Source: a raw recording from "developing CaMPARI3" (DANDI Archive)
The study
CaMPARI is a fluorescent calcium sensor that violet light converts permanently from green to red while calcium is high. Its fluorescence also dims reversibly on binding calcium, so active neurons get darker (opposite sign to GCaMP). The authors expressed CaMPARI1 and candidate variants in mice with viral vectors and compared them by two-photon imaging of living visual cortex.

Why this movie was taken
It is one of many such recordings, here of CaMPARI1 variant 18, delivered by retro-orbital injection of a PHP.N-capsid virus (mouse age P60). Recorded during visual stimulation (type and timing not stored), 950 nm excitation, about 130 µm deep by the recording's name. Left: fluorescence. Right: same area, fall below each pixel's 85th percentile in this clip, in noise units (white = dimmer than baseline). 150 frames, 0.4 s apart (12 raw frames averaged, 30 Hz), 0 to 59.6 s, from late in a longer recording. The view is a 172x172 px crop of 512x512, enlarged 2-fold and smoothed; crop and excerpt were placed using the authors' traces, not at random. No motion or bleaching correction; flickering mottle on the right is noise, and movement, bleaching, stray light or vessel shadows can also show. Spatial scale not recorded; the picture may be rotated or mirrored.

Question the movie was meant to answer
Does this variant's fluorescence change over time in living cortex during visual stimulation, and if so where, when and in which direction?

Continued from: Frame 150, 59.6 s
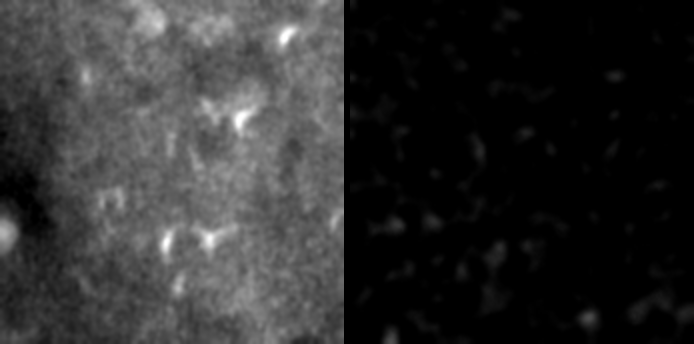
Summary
Neurons in upper-layer visual cortex carry CaMPARI1 variant 18. Firing admits calcium, the sensor binds it and dims; as pumps clear the calcium, fluorescence recovers. The neuropil dimmed together in five strong bouts, 3 to 4% deep on average, at about 4–7, 13–17, 18.4–20.8, 44.4–48 and 53–57 s, and in weaker ones of about 2 to 3% near 22, 25, 37.6 and 41 s. Each began within 1 to 2 s and most recovered more slowly; the third had only half recovered when the next began. They probably reflect many axons and dendrites active together, though blood absorption could contribute. One neuron beside the branched body was weakly dim from 35.6 s, fell about 15% by 38.0 s, half recovered within 2 s and was back at baseline by about 42.8 s, the clearest sign of firing. A probable second cell near the far edge formed a crescent at 14.4 s, fell 7 to 8% in the second, fourth and fifth strong bouts, began slightly before the neuropil and recovered later. A small bright body was about 7% dim at 0.0 s and recovered within 3 s; its cause is unresolved. The tissue ended bright at 59.2–59.6 s, with no evident lasting loss.

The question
Mostly answered. Fluorescence does change, and the direction seen is a reversible fall, as expected when CaMPARI binds calcium. The map shows only falls, so brightening was not tested equally. The best evidence is the neuron beside the branched body: weak ring at 35.6 s, steep fall from 37.2 s, deepest at 38.0 s, faint crescent at 40.8 s. Movement cannot explain it, because the tissue stayed registered sideways and the surroundings lost only about 2%. The neuropil bouts (for example 5.6, 15.2, 19.6, 45.6 and 54.0 s) probably report calcium too, but absorption by blood, light or a small depth change could contribute. A link to vision is likely but not proven: seven of ten shared dips recur at about 8 s spacing, and another mouse with this variant dimmed every 8 s at nearly the same point of the recording. Related work in mouse visual cortex used 4 s gratings followed by 4 or 8 s of gray (PMC9871923), but the stimulus times for this recording are not stored. Without spike recordings, sensitivity cannot be judged.

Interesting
1. The strongest single-cell event, at 38.0 s, came during a weak shared dip that fits the 8 s spacing, yet the neuron dimmed this strongly only once in the minute. It may prefer one of several stimuli shown in turn, with the neuropil responding weakly to each. I am fairly sure of the event, unsure of its cause. Repeats of each timed stimulus with simultaneous electrical recording would test it.

2. The far-edge cell led the neuropil slightly and outlasted it in three bouts. It may simply fire earlier and longer, or its cytoplasm may clear calcium more slowly than thin axons and dendrites, which have more membrane per volume. Confidence is moderate that this is one recurring site, low on the cause. Fast volume imaging with a calcium-insensitive structural marker would separate calcium from depth changes.

3. The shared dips may mix neural and vascular signals. Neuropil in mouse visual cortex responds strongly and coherently to gratings (PMC5519560), but gratings also lower the fluorescence of calcium-insensitive GFP as vessels dilate (PMC12119086). I am fairly sure of the dips and unsure of the mixture. Three dips, near 19.6, 24.8 and 41.2 s, fall outside the 8 s spacing and may follow arousal or slow vascular swings. Recording pupil, running and vessel diameter, with a calcium-insensitive fluorophore as control, would distinguish them.

